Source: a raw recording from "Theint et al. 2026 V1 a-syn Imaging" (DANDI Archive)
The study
Lewy body dementias involve alpha-synuclein aggregates in cortical neurons and impaired visual perception. Thy1-jRGECO1a mice received injections into primary visual cortex (V1) of either alpha-synuclein pre-formed fibrils, which seed aggregates, or a control solution, and were imaged awake through a cranial window over the following months.

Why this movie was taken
It is one of many recordings of spontaneous or grating-evoked activity, not chosen for what it shows. This one is spontaneous activity in front of a black screen, 1 month after injection, in the upper layers of V1 of an awake, head-fixed mouse; the file does not say which injection it got. Two-photon imaging of the red calcium indicator jRGECO1a, which brightens when neurons and their processes fire; aggregates are not reported. Left: fluorescence, fixed contrast. Right: same field, dF/F above each pixel's 30th percentile, 0% black to +80% white; faint flickering grain is photon noise. Pixels are 1.1 µm. A 59.6 s excerpt, 150 frames, 0.4 s apart (4 raw frames averaged). Frames were rigidly aligned; motion in depth remains. No stimulus events.

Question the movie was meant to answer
What spontaneous activity do V1 neurons and their processes show at this stage, for comparing fibril-injected with control mice?

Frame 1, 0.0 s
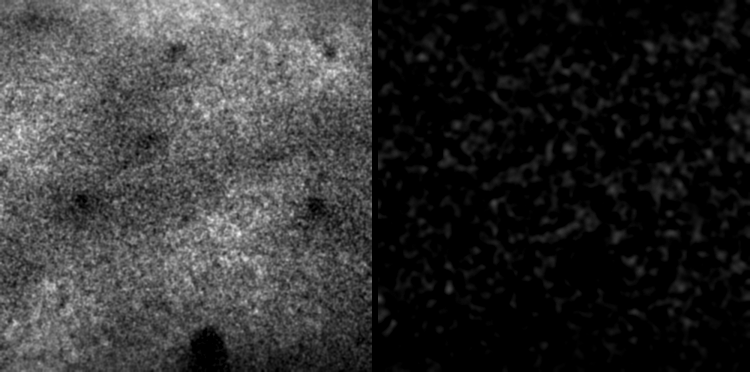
The tissue is upper-layer visual cortex, where the Thy1 promoter drives jRGECO1a mostly in excitatory projection neurons. When these cells fire, voltage-gated channels admit calcium, which binds the indicator and brightens it within tens of milliseconds. In V1 of Thy1-jRGECO1a mice the signal then halves in only about 110–180 ms (PMC6181368), so a brief burst can come and go within one or two of these frames.

Averaging the recording shows many ring-shaped cell bodies, roughly 10–13 µm across, set in an unresolved neuropil of dendrites and axons. The dark centres are nuclei, because the indicator carries a nuclear export signal (PMC4846379). The plane is therefore probably in layer 2/3, although photon noise hides most resting cells in single frames. The dark gaps are probably blood vessels, which lack indicator.

With only a black screen ahead, activity should reflect internal drive, arousal and movement. Seeded alpha-synuclein could alter it by disturbing presynaptic release or excitability, but the injection is unknown and aggregates are unseen.

At this moment the network is near baseline, with no cell convincingly active. A faint streak near the centre does not rise above the grain.

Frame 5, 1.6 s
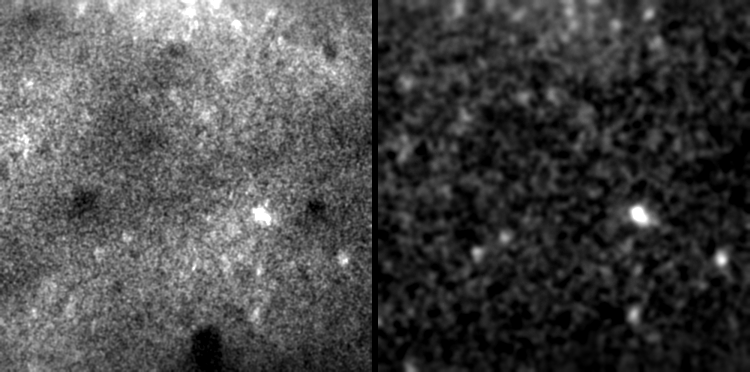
The upper-layer network moves from near rest into local firing, with calcium climbing in a tight group of neighbouring neurons close to a blood vessel. One cell is faintly raised at 0.4 s and reaches about 55% above baseline by 1.2 s. Then, at 1.6 s, two adjacent cell bodies about 10 µm away jump to over 60%. The brightest point therefore moves because different neurons fire in turn, and not because one branch lights up. Close neighbours could share synaptic input, though some of this overlap may be light spreading between touching cells.

Several other neurons light up separately by 1.6 s, the strongest near one edge at nearly 80%, whereas a cell beside the upper vessel flashes only at 0.4 s. The neuropil also brightens by about 11%, most toward one edge, as expected if many unresolved dendrites and axons carry more calcium.

At 1.6 s the outlines of resting cells and vessels lose contrast together, so the brain probably moved. That fits a movement or arousal bout driving the surge, but motion could also distort its size. The earlier central streak did not persist, so it was probably noise.

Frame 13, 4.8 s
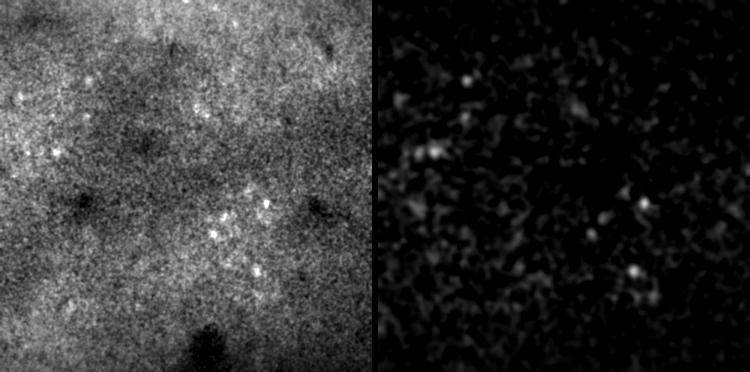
The strongest neurons of the first group stop firing and activity passes to other cells. One cell body holds a plateau near 60% above baseline from 1.6 to 2.8 s, while its neighbour has largely ended by 2.4 s. The first falls to about 38% at 3.2 s, lingers near 30–35% until 4.0 s and is at rest by 4.4 s. Repeated spiking probably sustained the plateau; the slow tail suggests some further spikes, because jRGECO1a itself decays faster. As it dims, a ring with a dark centre appears, the cytoplasm around a nucleus, so this is a cell body and not a cluster of branches.

A second neuron is high from 2.0 to 3.2 s, dips at 3.6 s and rises again at 4.0 s, so it follows its own schedule.

The neuropil peaks about 16% above baseline at 2.0 s, when cell and vessel outlines are still blurred by movement, then subsides. It surges again at 4.0 s, as several neurons on both sides fire together, which suggests shared input. Most are weaker by 4.8 s, but a neuron near one margin stays strongly raised.

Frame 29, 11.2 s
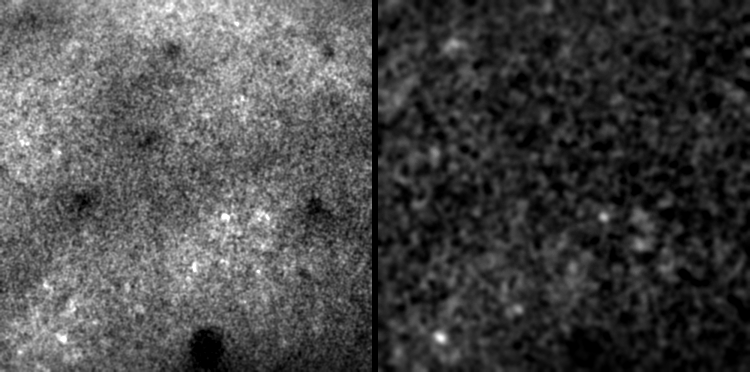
Activity shifts within the network: the central group weakens while neurons toward one edge fire more strongly. The marginal neuron already raised at 4.8 s stays roughly 50–70% above baseline from 4.0 to 6.8 s, the longest large event so far, and is near rest only by 8.8 s. With an indicator that halves in well under half a second, this needs spikes repeated over almost three seconds. A second neuron about 35 µm away joins it only from 6.0 to 7.2 s, so they overlap but probably receive partly separate drive; at that distance they are two cells.

Nearer the lower edge, one neuron is high from 5.6 to 6.8 s. Another close to it fires at 5.6 s and again, more strongly, at 8.0 s, so these neighbours also keep different schedules.

At 8.8 s the field is almost silent and the neuropil dips below baseline. The first marginal neuron then fires alone at 9.6–10.0 s. Its return at the same place shows a recurring cell.

The neuropil rises by about 15% toward 11.2 s, probably from diffuse input, as one central neuron active earlier returns and a new cell near the lower edge fires.

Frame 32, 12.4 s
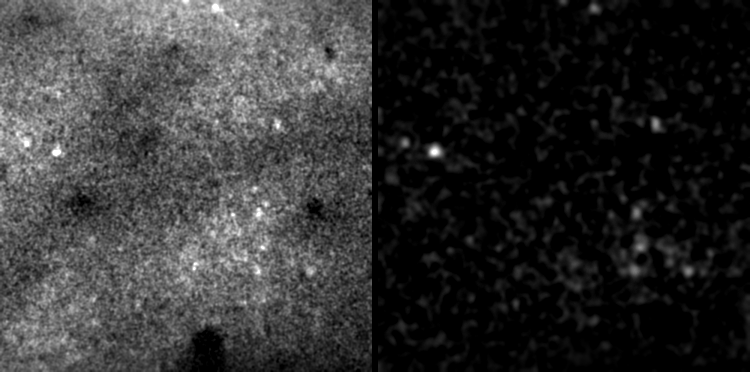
The network keeps a few neurons firing while the surrounding neuropil falls quiet. The cell near the lower edge, strongly raised at 11.2 s, weakens at 11.6 s and is near baseline by 12.0 s, as expected once spiking stops and calcium is cleared. The recurring marginal neuron farther up the same side climbs from about 40% to 60% above baseline at 11.6 s and holds there through 12.4 s, so it is probably spiking repeatedly. The neighbour that fired with it earlier brightens only weakly, so the two share some drive at most.

Across the field, one central neuron peaks above 60% at 12.0 s and has about halved by 12.4 s, close to the indicator's own decay. Other cells brighten on different schedules, which suggests sparse firing spread over several neurons.

The neuropil falls from about 13% above baseline to baseline by 12.4 s, while resting cells and vessels keep their contrast. A wane in the activity of many unresolved dendrites and axons therefore fits better than a shift of the focal plane, though the recording cannot separate neuropil calcium from other whole-field light changes.

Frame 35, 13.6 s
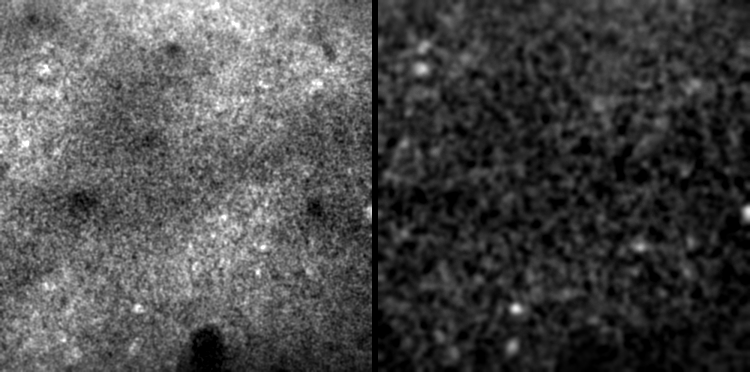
The network hands activity from one set of neurons to another while the neuropil brightens again. The marginal neuron is already declining at 12.8 s, when its weaker neighbour is modestly raised; the neighbour fades at 13.2 s and the stronger cell continues down to 13.6 s. The neighbour's rise is small, so this apparent turn-taking is only suggestive, but the two cell bodies lie about 35 µm apart and clearly do not rise and fall as one compartment.

Across the field, a neuron close to a small vessel fires through 12.8 and 13.2 s, then fades by 13.6 s. Near the lower edge, one cell is bright at 12.8 s and fades, while another appears at 13.2 s and persists. At 13.6 s a pair about 24 µm apart emerges near the top, and a neuron at the far margin rises to over 80% above baseline within one frame.

The neuropil climbs steadily to about 12% above baseline by 13.6 s, most toward the top. Diffuse input linked to arousal or movement could cause this. Resting cells keep their outlines throughout, so there is no sign that the new cells were simply carried into focus.

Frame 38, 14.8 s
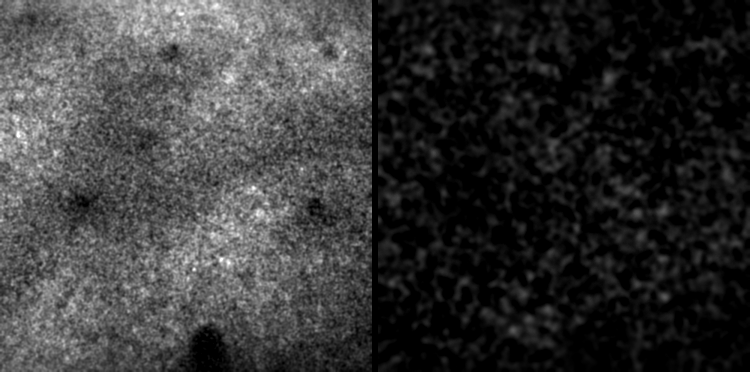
The network falls back to near rest after a last series of brief, scattered events. The marginal neuron fires again at 14.0 s, about 65% above baseline, drops to 47% at 14.4 s and to 17% by 14.8 s, as expected when spiking stops and calcium is cleared. The neuron at the opposite margin fades over the same period. Near the lower edge, one cell ends by 14.0 s as another brightens briefly, while the neighbouring pair near the top stays raised through 14.4 s and is lost with the rest, so these two neurons may share drive. Two further cells are clear only at 14.4 s, one beside a small vessel.

By 14.8 s almost every active cell has faded and the neuropil is at its lowest for this interval. This does not require the tissue to move. In these mice the signal halves in about 110–180 ms (PMC6181368), so cells at different stages of decay can all disappear within one 0.4 s frame. Resting cells and vessels also keep their contrast. A shared wane in drive is the simpler explanation for the quiet.

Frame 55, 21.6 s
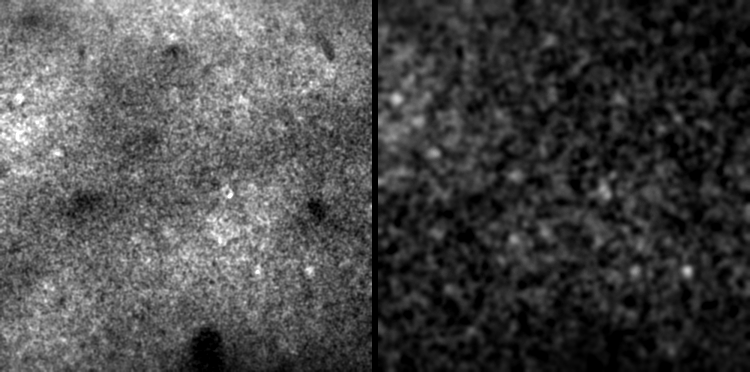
The network leaves its quiet spell through strong, sparse firing in individual neurons, and then the neuropil brightens broadly. The recurring marginal neuron is raised at 15.6–16.0 s, near baseline at 17.2 s and strongest at 18.8 s, about 67% above baseline. It stays 30–50% raised to 21.6 s, which needs repeated spiking. Its neighbour joins more weakly at 18.4–18.8 s, so they probably share some drive. The neuropil is near its lowest at 19.2 s, while the neuron is still high, so its firing does not simply follow the diffuse signal.

A neuron near the lower corner fires at 16.4–16.8 s, over 60% above baseline, and is at rest by 17.2 s. On the opposite side two neighbouring neurons, about 24 µm apart, are active together at 18.0–18.4 s, one much more strongly. Both are quiet at 19.2 s, and then the other leads, at about 70%, at 20.8 s. This exchange of leadership suggests common input weighted differently in two cells. A cell beside an upper vessel is seen only at 18.4 s.

By 21.6 s other neurons are active and the neuropil is about 13% up, most on the first side, as arousal or movement could produce. Cell outlines show no sign of a plane shift.

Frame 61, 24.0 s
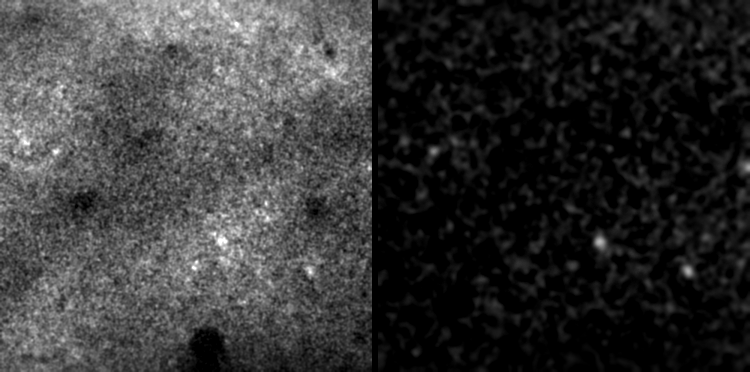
The network lets its broad activity fade and then concentrates firing in a few neurons. The neuropil dims from 21.6 to 22.8 s, mostly on the side that led the rise, as expected if diffuse input wanes. It recovers at 23.2–23.6 s and is lowest at 24.0 s.

One neuron toward the lower edge, raised at 21.6 and 22.0 s, drops at 22.4 s, returns at 22.8 s and reaches 84–90% above baseline at 23.2–23.6 s before halving at 24.0 s. This two-frame peak probably reflects a burst of repeated spikes. Two nearby cells differ: one rises at 23.2–23.6 s as a clear ring around its dark nucleus and is almost gone by 24.0 s, the other appears abruptly at 23.6 s and is still raised at 24.0 s. Partly shared drive to separate neurons could produce this overlap.

Other cells flash only at 22.0 s. The recurring marginal neuron now stutters weakly, raised at 21.6, 22.8 and 24.0 s but low at 22.4 and 23.2 s. With so fast an indicator, intermittent spiking would produce gaps of this kind, and resting cells elsewhere keep their outlines, so there is no need to invoke movement out of the plane.

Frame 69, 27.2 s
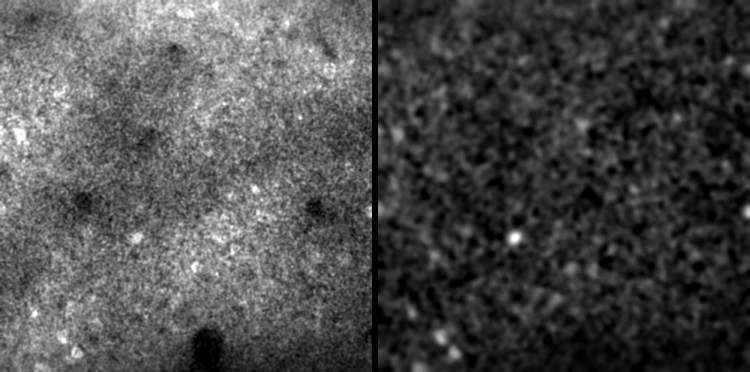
The network passes through a brief lull, then activates a fresh set of neurons as the neuropil brightens. At 24.4–24.8 s a central neuron is nearly 60% above baseline. It lies about 16 µm from the one active at 24.0 s, so firing has passed to a neighbour. Both are quiet by 25.2 s, as expected once spiking stops. Near the centre, another neuron rises above 50% at 25.6 s and stays up at 26.0 s, while weaker neighbouring spots join at slightly different times, so they may share part of their input.

By 26.8 s the lower-corner neuron that fired at 16.4–16.8 s is active again, with a small cluster near it and a neuron closer to the centre. One cluster member had been weakly raised at 25.2 s, so it too recurs. At 27.2 s the cluster persists and the strong corner cell has mostly faded, while a different central neuron rises above 80% and the cell at the far margin also peaks.

The corner cell's loss within 0.4 s is what this indicator's decay would give after a short burst, so movement in depth is not needed. The broad neuropil rise, about 13%, could be arousal-linked input.

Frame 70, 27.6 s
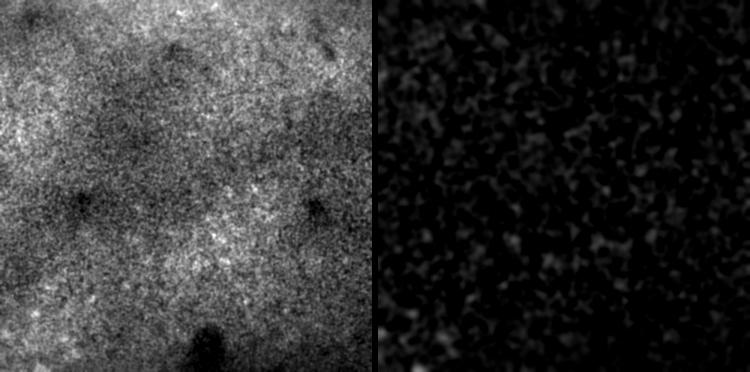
The network falls abruptly quiet, probably because a brief shared surge of firing ended. The central neuron that appeared at 27.2 s drops from over 80% to about 20% above baseline 0.4 s later, and the cell at the far margin goes from about 65% to baseline. In V1 of Thy1-jRGECO1a mice the signal halves in about 110–180 ms (PMC6181368), so falls of this size are expected within one frame once spiking stops. They are therefore reasonable evidence of short bursts.

The neuropil also falls by about 12%, almost equally in every part of the field. Resting cells look dimmer with it, but after allowing for overall brightness their outlines keep normal contrast, as do the vessels, so there is no sign that the tissue left the plane. A drop in calcium across many unresolved dendrites and axons could explain this uniform change, although a change in whole-field light cannot be excluded.

In the lower corner, two members of the active cluster fade to weak traces, but another spot at the margin stays raised and probably marks a neuron that is still firing.

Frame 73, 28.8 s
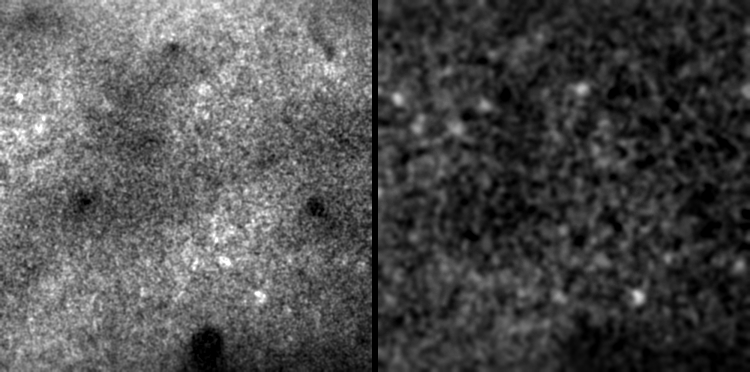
The network goes from isolated, brief firing to wider activity, with a quieter frame in between. At 28.0 s one neuron on the lower flank, with the ring shape of a cell body around its nucleus, is about 60% above baseline, with weaker cells beside an upper vessel and nearer the lower edge. By 28.4 s the strong cell is down to about 24%, which is the decay this indicator gives after a short burst, and no other neuron has yet taken over.

At 28.8 s the neuropil rises to about 14% above baseline, most along one side, and a new set of neurons fires. Four loosely grouped cells on that side rise together to roughly 45–55%, and a cell toward the lower centre is slightly stronger; another rises near the top. Because the four lie tens of micrometres apart, they are separate neurons, and their shared onset points to common input, perhaps during arousal. A central cell that shines with little dF/F is probably a neuron with bright resting fluorescence and not an active one. Resting outlines stay close to normal contrast, so a plane shift is not the obvious cause.

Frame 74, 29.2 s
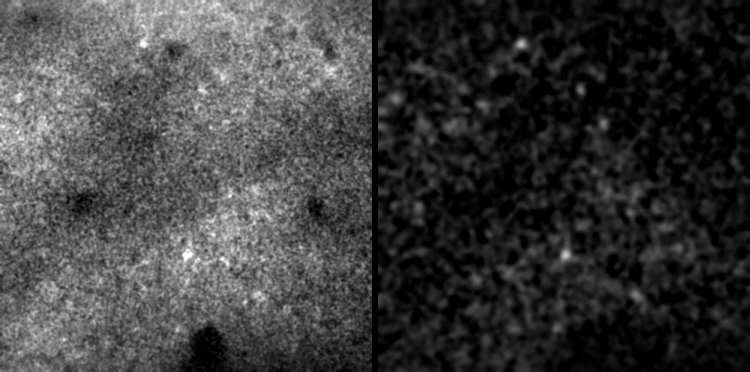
The wider activity does not last: the neuropil falls by about 10% and the four neurons that fired together at 28.8 s weaken together 0.4 s later, from about 50% to 20–30% above baseline. The strong cell toward the lower centre also halves. Loss of this size matches the indicator's own decay, so a short shared drive has probably ended and no further spikes have followed in most of these cells.

Meanwhile two other neurons, already faintly raised at 28.8 s, climb to nearly 50%, one near an upper vessel and one in the lower centre. Because they brighten while the neuropil dims, they are probably driven separately, and their later peak could mark the tail of the same network event reaching other cells.

Resting cells and vessels keep nearly normal contrast, so movement of the plane is not needed to explain either the fading or the new cells. With frames 0.4 s apart, however, the order of spikes within the event cannot be resolved.

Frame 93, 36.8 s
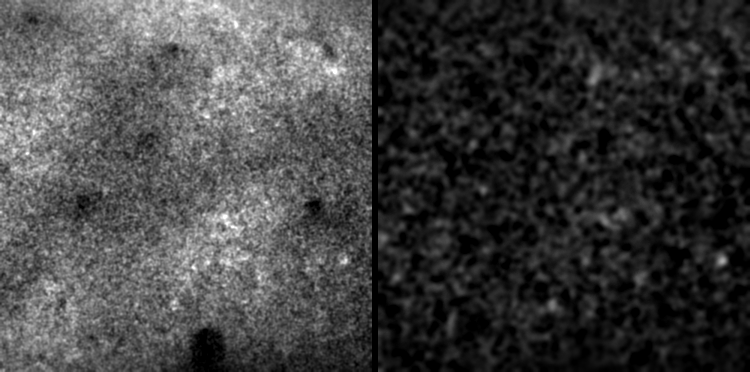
Neurons fire sparsely, fall nearly silent by 32.8 s, then recover as scattered events. The lower-centre cell seen at 29.2 s is already at baseline by 29.6 s, so it fired only briefly. Activity near the top at 30.0–30.4 s comes from a neighbour about 13 µm away. A central neuron fires strongly at 30.8–31.2 s; it was also active at 24.4–24.8 s. A cell at the margin shows the largest rise, over 90% above baseline, and holds it for two frames, 31.6 and 32.0 s, before decaying by 32.8 s. Only a weak site beside a vessel stands out then, and resting outlines are normal, so weaker shared drive probably explains the lull.

The neuropil then recovers. One compact neuron reaches about 55% at 35.6 s and is gone by 36.0 s, a single brief burst. A flank cell is raised at 34.0–34.4 s, again at 35.6 s and most at 36.8 s, with rests between, so it fires in separate bursts.

The marginal neuron that was active for much of the first 22 s stays silent throughout, although its resting fluorescence remains, so its drive has probably lapsed.

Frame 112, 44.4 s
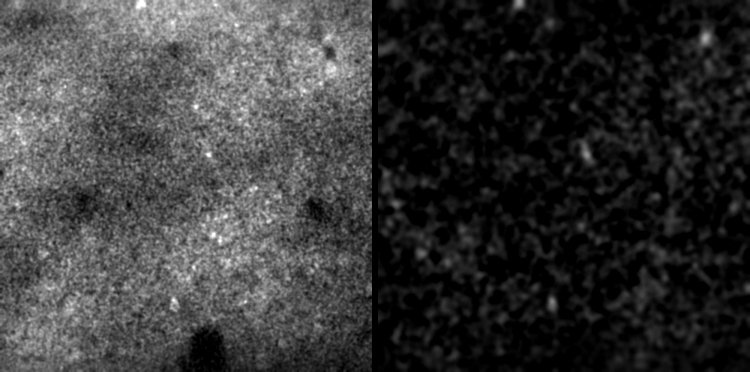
The network stays sparse, with several strong but brief events while the neuropil rises and falls. The flank cell active at 36.8 s is near rest by 37.2 s. At 39.2 s a neuron beside a vessel on the opposite side jumps to about 80% above baseline while the neuropil is at rest, so this is local firing. It holds near 75% at 39.6 s, when a neighbour joins and the neuropil rises by about 10%, and others fire at 40.0 s, including the cell that held the plateau at 1.6–2.8 s. All have faded by 40.8 s. Firing in one cell shortly before a wider event suggests, but cannot show, that it belongs to the same ensemble.

A second broad rise at 43.6 s again comes with strong neurons: one near the lower edge at 43.6–44.0 s and a central one peaking at 44.0 s, each above 70%. Between these episodes the neuropil dips, lowest at 42.8 s. A lower-edge cell active at 36.8 s is raised again at 44.4 s, probably the same neuron.

A cell beside the upper vessel is raised at 42.0, 43.2 and 44.4 s and had flashed at 0.4 s. It may fire repeatedly, but changes in the vessel's edge could also raise dF/F there.

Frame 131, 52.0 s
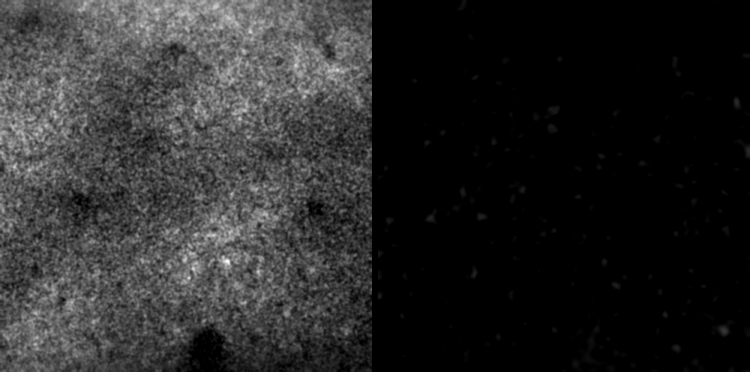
The network keeps firing in brief, scattered events, then falls almost silent by 52.0 s. Two neurons far apart, one right of centre and one at the margin, rise together at 45.2 s and are still high at 45.6 s, but both have faded by 46.0–46.8 s, as expected once spiking stops. The marginal one also fired at 13.6, 20.8, 27.2 and 31.6 s, so it is one of the most persistently recurring cells. A different neuron farther up the margin is active at 46.8 s, lost by 48.0 s and stronger, near 70% above baseline, at 49.2 s with a decaying tail at 49.6 s, so it fires intermittently. An isolated neuron near the lower edge stands out at 48.0 s while the neuropil is dim.

The lower-edge cell active at 44.4 s is faintly raised at 46.8 s and clear again at 50.8 s, which supports one recurring neuron over noise.

The neuropil dips at 49.6 s, rebounds to about 10% above baseline at 50.0 s and reaches its lowest point of the excerpt so far, about 9% below, at 52.0 s. Resting cells keep normal contrast relative to this dimmer field, so waning shared activity fits better than a move out of the plane.

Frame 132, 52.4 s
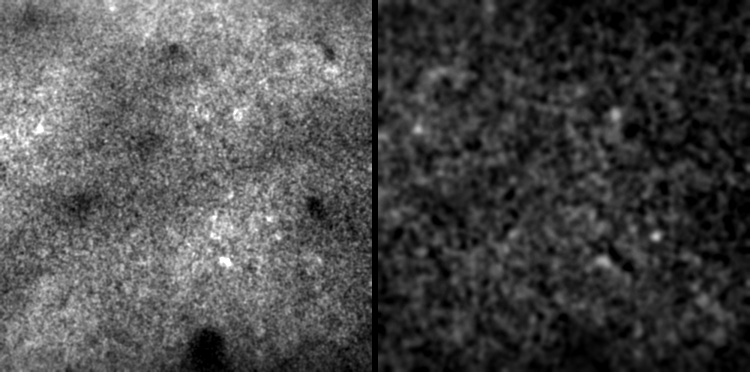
The network's near-silence at 52.0 s ends within 0.4 s in a rise across the whole neuropil, from about 9% below baseline to 14% above it. The rise is similar in every part of the field, 21–28%. Calcium can brighten jRGECO1a this quickly, so a sudden shared input, as in arousal or movement, could produce it. A change in overall collected light, for example as the animal moves, is an alternative.

Return of the tissue into focus is not well supported. Resting cells look clearer because everything is brighter, but relative to the field their outlines are no sharper than before, and vessels keep their contrast.

Above the broad rise, only a few cells stand out: one right of the centre, nearly 60% above baseline, a ring-shaped cell body in the upper centre, one near the opposite side and a central cell with bright resting fluorescence. Part of each signal is the shared rise itself. The isolated cell right of the centre is the best candidate for firing of its own, but one frame cannot separate a short burst from noise riding on a brighter field.

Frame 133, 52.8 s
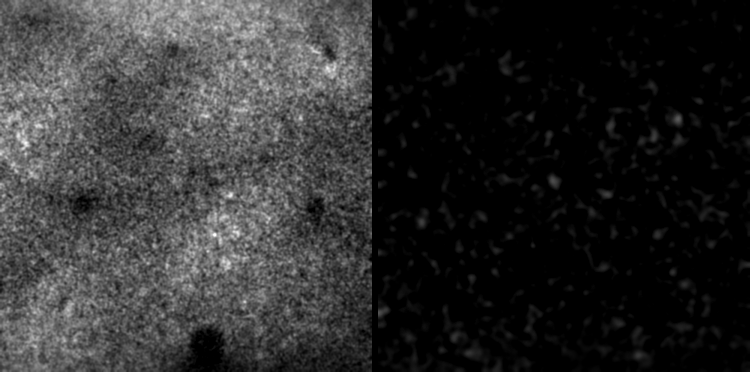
The network drops back to near-silence, undoing the previous brightening within 0.4 s. The neuropil falls by about 15% in every part of the field and ends some 5% below baseline. A brief shared volley could do this, because jRGECO1a in these mice loses most of its signal within 0.4 s once firing stops. A transient change in collected light during movement would look similar, and nothing recorded here separates the two.

A move out of the plane is not supported: resting cells dim in proportion to the field but keep their relative outlines, and the vessels keep their contrast.

The isolated cell right of the centre falls from nearly 60% to about 12% above baseline. That is compatible with a short burst and fast indicator decay, so its disappearance does not count against real firing, but a single bright frame remains weak evidence.

A few weak spots remain in dF/F, barely above the grain, so no neuron is convincingly firing here.

